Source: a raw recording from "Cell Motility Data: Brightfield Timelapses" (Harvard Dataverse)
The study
Human lung fibroblasts (CCL-151) were embedded in 3D light-crosslinked PEG-peptide hydrogels carrying the RGDS adhesion peptide, with 0 or 10 mM of a self-assembling collagen-mimetic peptide linker (CMP1a), to test how the matrix affects cell motility.

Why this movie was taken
It is one of a set covering three gels per condition and two fields per gel, imaged in one session. This is the 10 mM condition (half of the linker reactive groups), gel 1, field 1, at 37 C and 5% CO2. No stimulus during imaging is recorded. Grey is transmitted light (laser-scanned brightfield, 10x/0.3), with no fluorescent marker. There are 25 frames, 30 min apart, from 0 to 12 h (about 24 to 36 h after encapsulation). Scale 1.248 µm per pixel; field 639 µm wide. Each frame is one fixed focal plane from a z-stack, so cells above or below it are blurred. Drift is uncorrected: the field shifts by an estimated net 135 µm right and 70 µm up, in steps of up to about 30 µm; focus can drift and background brightness can change. Motion shared by all objects is not migration. Contrast was scaled linearly to 8 bits.

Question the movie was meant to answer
Do fibroblasts in the 10 mM CMP1a gel change shape or position relative to their surroundings over 12 h, and if so, how?

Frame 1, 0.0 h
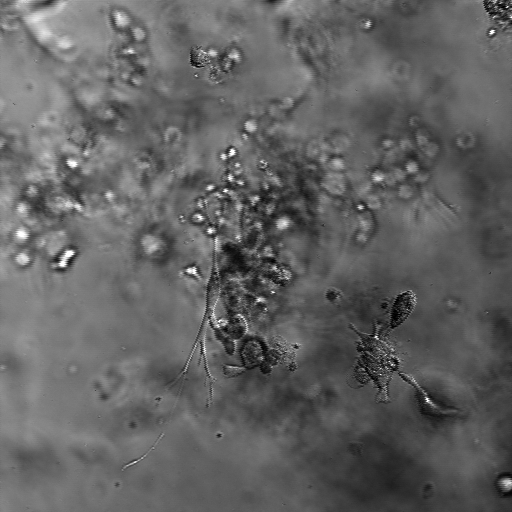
Human lung fibroblasts are held in a 3D PEG-peptide gel, about a day after encapsulation. To spread in such a matrix, fibroblasts generally grip adhesion ligands through integrins (RGDS here), push out actin- and microtubule-supported protrusions, pull with actomyosin, and make room by cleaving or deforming the mesh, typically with matrix metalloproteinases. The CMP1a linker self-assembles as collagen peptides do, so it may add fibril-like structure; in related gels, such assembled links let an otherwise elastic network relax stress (PMC13306593). The movie asks whether cells in this gel reshape or move relative to their neighbours over 12 h; with no 0 mM gel in view, it cannot isolate the linker's effect.

The population is already mixed. Beside the central cluster, one fibroblast has polarised into a slender body whose forked processes reach roughly 200 µm into the gel, so at least some cells have gained adhesion and space. A fainter thread beyond may be its continuation or another cell's process. To one side, a compact, granular body, either one cell or a small clump, bears several short arms, suggesting probing in several directions. A tapered spindle, swollen at its middle, ends at its edge; it could be a long process but looks more like a neighbouring fibroblast. Many others remain round and clustered, perhaps not yet spread, confined or dying; those out of focus cannot be judged. Brightfield does not show viability, and one frame cannot show migration.

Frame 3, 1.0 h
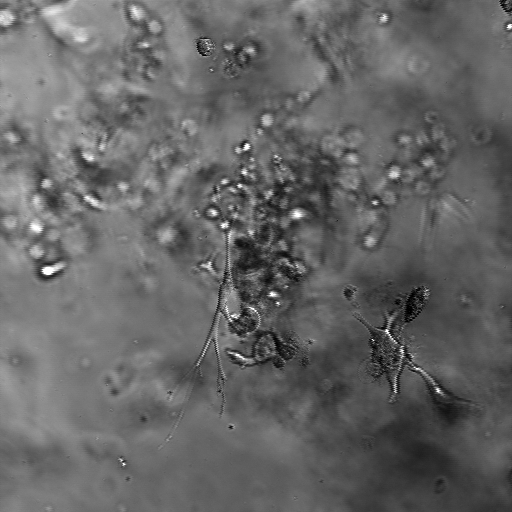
The fibroblasts are already remodelling their shape within an hour, with extension and retraction running side by side. The granular body becomes a star: its arm toward a rounded neighbour lengthens by roughly 15 µm and its body narrows, suggesting that cytoplasm and actin-supported structure are being redirected into adherent arms under contractile tension. The tapered spindle beyond it is most likely a separate fibroblast: at 0.5 h its blunt near end stands roughly 10 µm clear of the star, and by 1.0 h a fine bridge joins the two. They now look like one branched cell, although they are probably neighbours in contact.

The fine thread beyond the forked fibroblast beads, then shortens and straightens, its visible end drawing back some 35 µm and leaving a speck near the former tip. Lost adhesion and contraction would explain this better than defocus alone.

At the edge of the lateral cluster, a bright cell narrows toward open gel, then its bulk follows, leaving a tapered rear. It moves roughly 45 µm relative to neighbours, so shared drift cannot explain it; the sequence fits protrusion followed by body advance. Beside the fork, a thick, bright protrusion also pushes out from beneath a rounded granular cell.

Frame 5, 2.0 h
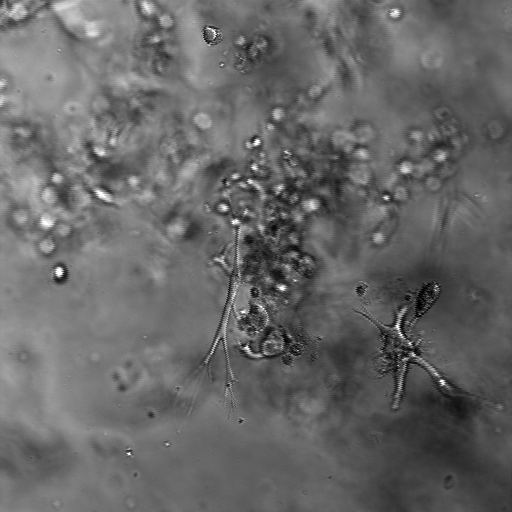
The star-shaped body keeps feeding material into its arms. Its granular mass shrinks as a side arm, short at 1.0 h, lengthens by roughly 19 µm and thickens. The spindle that faced it across a gap now runs smoothly into its edge: the spindle's central swelling has moved about 9 µm toward the star while its far tip reaches some 15 µm farther out, as expected if a neighbouring fibroblast lengthens while gripping or sliding under the star. Their border cannot be seen. The oval cell beside them moves only with the shared drift, so these gains are real. A spiky fringe now surrounds the body, perhaps retraction fibres or membrane left as it contracts.

The forked fibroblast redistributes its reach. Its fine thread holds until 1.5 h, then its tip pulls back about 18 µm and leaves a speck where it ended, a second retraction that fits a failed anchor under tension. Meanwhile, its shorter branch lengthens by about 10 µm and splits into fine prongs, probably testing new adhesions.

The bright cell draws in its tapered rear by 1.5 h and rounds up, moving only about 13 µm farther from the cluster. Rear release during migration fits, but lost adhesion, mitotic rounding or early death would look similar. A granular rounded cell beside a small separate cluster has moved nearly 20 µm away from it since 0 h; most other round cells stay put relative to one another.

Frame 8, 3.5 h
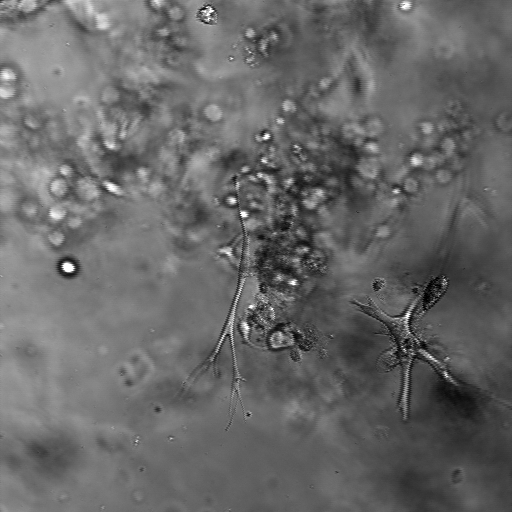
The two spread fibroblasts keep trading one anchor for another, while two compact cells leave their neighbours. The star-shaped cell extends two arms relative to its neighbours: the side arm by about 23 µm and the arm toward the cluster by about 15 µm, with that tip forking. Its body slims and the spiky fringe thins, leaving a rounded lobe, so membrane and cytoplasm are probably still flowing into arms.

The forked fibroblast's longer branch holds until 2.5 h, then its thread retracts roughly 40 µm. The shorter branch's two prongs grow by over 20 µm while the fork stays put, suggesting that adhesion and polymerisation are regulated separately in each branch. A process at its opposite end also becomes clearer, though focus may contribute.

Near the small granular cluster, a compact cell keeps moving away, about 20 µm more against drift without long arms, through either rounded-mode migration or a loose pocket. Beside the fork, the bright protrusion under the rounded granular cell has become a slim, curved body of its own. Its bulk moves about 23 µm and trails a thin tether back to that cell, as expected of a cell squeezing free of a neighbour that hid it. The bright cell by the lateral cluster stays round and stationary; without division by 3.5 h, mitosis looks less likely.

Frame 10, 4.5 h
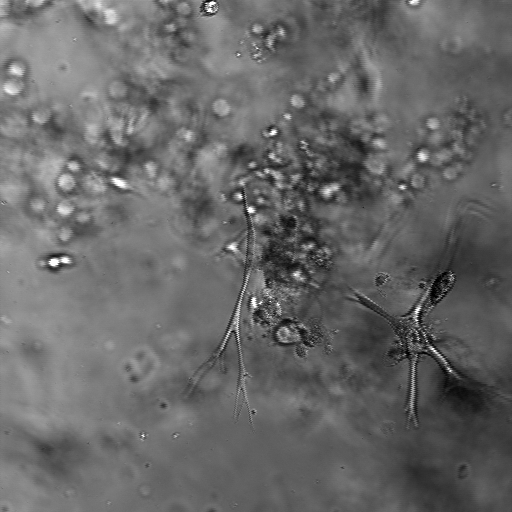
The bright cell beside the lateral cluster leaves its rounded state and begins to respread. It is round at 3.5 h, oval by 4.0 h, and by 4.5 h has two bright lobes about 17 µm between centres plus a dim, thin third lobe reaching toward open gel. A spindle and contractile ring can leave two touching bodies, but the extra protrusion fits better with one cell constricting as it pushes out a new front. Division is not excluded; two bodies that move apart would support it.

The star-shaped cell still extends its two arms, by about 14 µm on the side and 20 µm toward the cluster. The side tip splits into prongs, while the other arm keeps its fork, one prong becoming finer and longer. The pale outline of its rounded lobe shrinks around a denser core, perhaps as cytoplasm redistributes.

The forked fibroblast shifts reach between prongs of its shorter branch: one lengthens roughly 16 µm while the other barely changes. Its opposite end draws back about 13 µm, consistent with local loss of adhesion while the fork stays anchored.

The slim cell beside the fork loses its tether to the rounded granular cell by 4.5 h and its bulk moves about 25 µm, so rear release has freed it.

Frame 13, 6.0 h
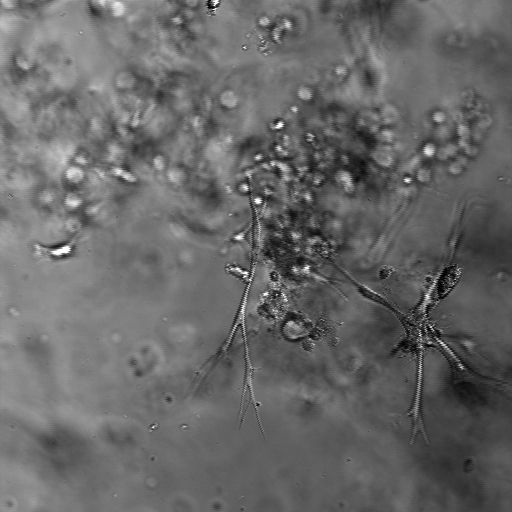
The bright cell beside the lateral cluster is respreading as one cell. Its two bright lobes merge by 5.0 h into a single crescent, with a ruffled end pushing toward open gel and a fine process on the side facing the cluster. Such repolarisation shows that it is alive, and with no second body moving away, the earlier lobes are better read as shape change than division.

The star-shaped cell speeds up its outgrowth: its side arm gains about 30 µm and its cluster-facing arm about 40 µm, one prong reaching the granular cluster edge while the other withdraws. A spindle-shaped swelling stays where that slender tip begins. The core of its rounded lobe draws out into a short point. A thin process also emerges from the cluster nearby; contact is unproven.

The forked fibroblast now extends both short-branch prongs, by roughly 20 µm each, while its opposite end stops retracting, suggesting a regained anchor there.

The slim cell freed from the rounded granular neighbour travels about 40 µm and crosses this fibroblast's shaft, at least in projection. It is beaded and lobed with fine spikes as it crosses and a short rod by 6.0 h, so weakly adherent, bleb-like movement through loose or remodelled gel is likely.

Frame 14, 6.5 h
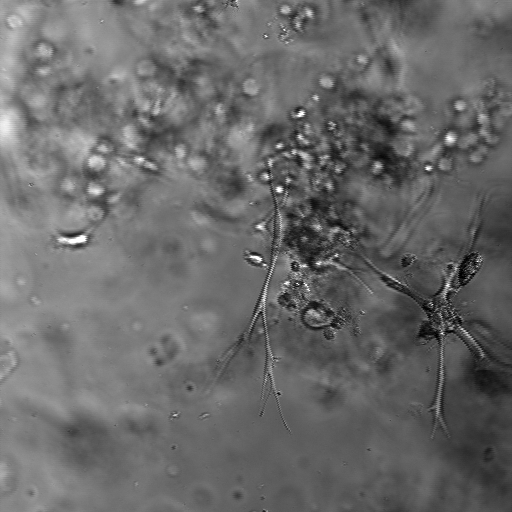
The crescent-shaped fibroblast beside the lateral cluster is moving its bulk forward behind a front that holds still. Its bright bulk shifts about 10 µm relative to neighbours and now fills most of the formerly ruffled end, while its opposite end draws in by a similar distance, making a smoother bar. Its fine process runs more continuously to the rounded neighbours and looks perhaps 10 µm longer, although focus may contribute. Cytoplasm flowing into a held protrusion, squeezed by contraction at the rear, would explain this.

The star-shaped cell's side arm gains another 6–9 µm, but the swelling on its cluster-facing arm keeps its position, so outward cargo flow is not supported here. The thin process from the cluster grows by roughly 8 µm. One prong of the forked fibroblast's shorter branch lengthens similarly while the other holds, again suggesting separately regulated tips.

The compact cell beside its shaft shortens and nearly stops, perhaps between migration steps. Most rounded cells move only with the shared drift.

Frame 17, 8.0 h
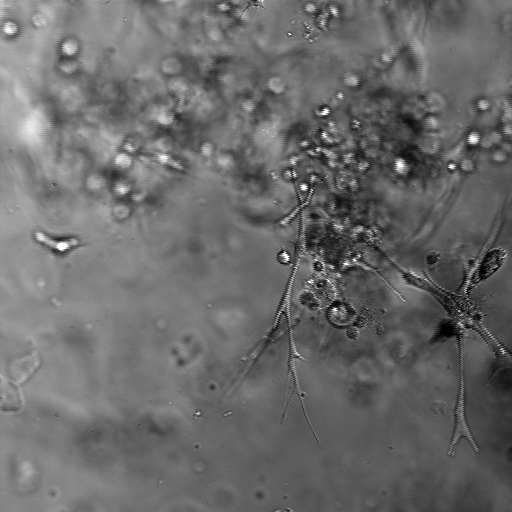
The bright fibroblast beside the lateral cluster is now migrating as a single unit. Its fine process toward the rounded neighbours is gone by 7.0 h, while a dim lobe appears on the opposite side, so losing this rear tether probably freed it. Its bulk follows by 7.5 h, and by 8.0 h it has a long, bent leading arm and a tapered rear. It moves about 50 µm away from its neighbours in 1.5 h, a pace that suggests pre-existing space or compliant gel as well as any mesh cleavage.

The two anchored cells lengthen without relocating. The star-shaped cell's side arm gains about 23 µm as its prongs spread apart, and its rounded lobe becomes a dense cone drawn to a point, probably a new arm starting out of focus. The forked fibroblast's short-branch prongs gain roughly 12 and 19 µm.

A third fibroblast spreads across the forked cell's shaft. It has sat beside the shaft as a small triangular body; its upper arm grows on the shaft's far side, and by 8.0 h its bright body and lower arm have drained into one rod lying across it, as expected when a cell body moves into its own protrusion.

The cluster's thin process gains about 16 µm, while the compact cell beside the shaft rounds up and nearly stops.

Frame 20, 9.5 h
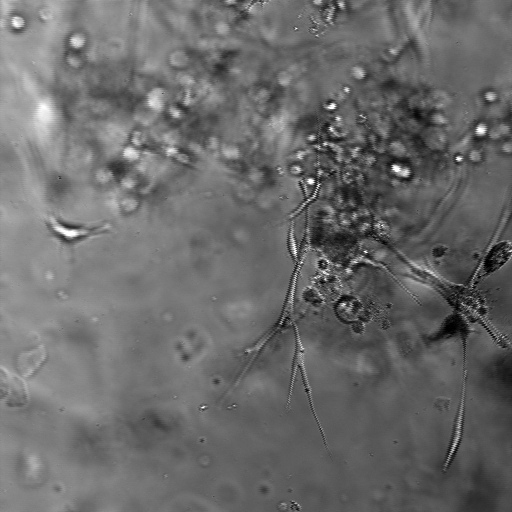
The fibroblasts are now choosing between competing protrusions. The compact cell beside the forked fibroblast's shaft, round at 8.0 h, becomes a spindle roughly 50 µm long lying along that shaft by 8.5 h and lengthens further. It is therefore alive and can spread, probably guided by its neighbour's surface or the space it opened, although true contact is unproven.

The bright migrating fibroblast stops travelling away. Its leading arm narrows while its former rear extends about 25 µm back toward its neighbours, as if front and rear signalling had rebalanced or reversed.

The star-shaped cell's side arm loses one prong between 8.5 and 9.0 h while the survivor gains about 30 µm. The arm thins near the body and thickens distally, suggesting outward cytoplasmic flow, and the dark cone opposite extends into a further arm. The forked fibroblast makes a similar choice: one short-branch prong gains about 20 µm while the other retracts about 10 µm. Its opposite end also draws back about 20 µm and the crotch of its fork advances about 14 µm, so its body may be starting to shift toward its branches.

A bright, lobed cell in the central cluster again shows two lobes, as it did briefly near 7.5 h before merging, so changing shape or blebbing is likelier than division.

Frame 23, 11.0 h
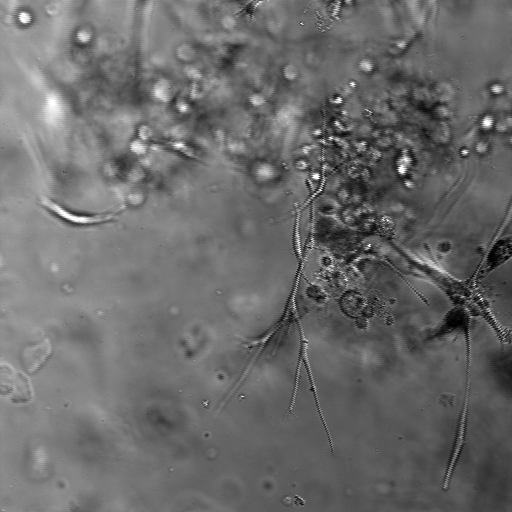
The bright fibroblast has switched from travelling to anchored spreading. Its former rear reaches the edge of a rounded neighbour by 10.0 h, in projection, while its opposite end also extends; tip-to-tip length grows from roughly 83 to 104 µm. Its angular body shifts about 10 µm toward its neighbours and smooths into an arc, as expected if actomyosin tightens the cell between two regained anchors.

The forked fibroblast reverses its earlier choice: the prong that retracted gains roughly 20 µm and splays at its tip, while the other nearly stalls. The 9.5 h note's "choosing" was therefore temporary. Its longer branch also extends a thread by about 20 µm.

The fibroblast lying across its shaft now runs a very thin, straight process into the cluster, about 80 µm beyond the shaft by 11.0 h and some 25 µm longer than at 9.5 h.

The star-shaped cell's side arm gains some 28 µm. Its swelling moves about 20 µm outward, and the thinned stretch behind it retreats from the body too, so either cytoplasm is flowing distally or a separate spindle-shaped cell is travelling outward along the arm.

The bright lobed cell in the central cluster stays a doublet until 10.5 h, then reorients into several lobes. Blebbing, overlap or fragmentation during death all remain possible.

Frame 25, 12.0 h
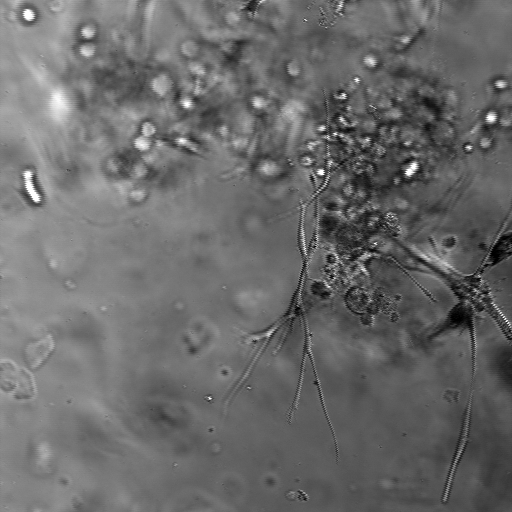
The bright fibroblast lets go of its neighbours and migrates again, so the anchored spreading noted at 11.0 h was a pause. By 11.5 h the end facing the rounded neighbour draws back nearly 60 µm while the far end pushes out; by 12.0 h the cell is a compact bar about 40 µm long. Its centre moves roughly 70 µm relative to its neighbours in an hour. Rear release with actomyosin contraction fits; such speed probably needs existing space or compliant gel. A faint curved trace along its former position could be a retraction fibre or a track in the gel.

The anchored cells still lengthen: the star-shaped cell's side arm by about 23 µm and the forked fibroblast's short-branch prongs by about 9 and 12 µm. The bend that marked the star arm's swelling now stays put while the tip runs ahead and the outer arm becomes more even in thickness, so transport and tip growth are no longer in step. The thin process of the fibroblast across the shaft grows about 15 µm farther through the cluster. The central lobed cell shortens into one tilted, two-lobed body without respreading, leaving its fate unresolved.

Over 12 h, some fibroblasts therefore elongate in place and a few relocate, while many rounded cells stay put.

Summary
Lung fibroblasts in this gel appear to reshape by extending and anchoring protrusions, releasing weak anchors and contracting. Integrin grip on RGDS, actomyosin pulling and matrix cleavage are the known machinery; none is measured here.

Two modes stand out. Anchored cells lengthen in place. The star-shaped body turns from a compact granular mass (0 h) into a branched form by 3.5 h, and its side arm grows from about 85 µm then to about 240 µm at 12 h. Its far-side branch is probably a neighbouring spindle-shaped fibroblast, separate at 0.5 h. The forked fibroblast loses thread tips early (0.5–3.5 h) while its shorter branch extends, with prongs that advance, stall and retract separately. A third fibroblast, triangular beside its shaft, becomes a rod across it by 8.0 h and sends a thin process into the cluster.

Mobile cells alternate travel with rest. The bright fibroblast advances by 1.0 h, rounds by 1.5 h, respreads from 4.5 h without dividing visibly, migrates by 8.0 h, pauses and spreads through 11.0 h, then detaches and moves again by 12.0 h. A slim cell slips from a rounded granular neighbour (2.5–4.5 h), crosses the forked fibroblast's shaft by 6.0 h, then spreads along it by 9.5 h. Many rounded cells neither spread nor leave their neighbours.

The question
Yes: some fibroblasts change shape, and fewer change position relative to their surroundings. The star-shaped and forked cells elongate and rebranch with little relocation, although the forked cell's rear end and fork shift 14–22 µm toward its branches (8.0–9.5 h). The bright fibroblast relocates, moving about 50 µm between 6.5 and 8.0 h and about 70 µm between 11.0 and 12.0 h; the slim cell moves about 40 µm between 4.5 and 6.0 h. Neighbours share only the drift, so these movements are real.

The movie answers the question partly. One focal plane hides vertical movement and leaves blurred cells unscored, cell boundaries in clusters are unclear, and viability is unknown. Without a 0 mM gel here, none of this can be attributed to CMP1a; a 0 mM field from the same set also contains cells with long processes, so elongation alone is not specific.

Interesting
1. The star-shaped body's side arm carries a swelling that moves about 20 µm outward (9.5–11.0 h) with a thinned strand behind it, then holds while the tip runs ahead. It could be cytoplasm, a nucleus moving outward, or a separate cell leaving a clump. The movement is fairly certain, its identity is not. Nuclear and membrane dyes with confocal stacks would distinguish these.

2. The bright fibroblast switches between compact travel and anchored spreading, and can reverse direction. Its bursts may exploit soft or open gel, not only newly cleaved matrix: in gels with 9 mM of a related peptide, stress half-relaxed in about 50 min, while peptide-free gels barely relaxed (PMC13306593). I am confident of the switching, but not of the cause. Embedded beads, a metalloproteinase inhibitor and a myosin inhibitor would test gel displacement, cleavage and contraction.

3. The slim cell spreads along another fibroblast's shaft, suggesting guidance by that cell's surface or an opened path. Alignment is clear in projection; contact is uncertain. Two-colour 3D imaging would test contact, and ablating the shaft before spreading would test whether the cell itself is needed.

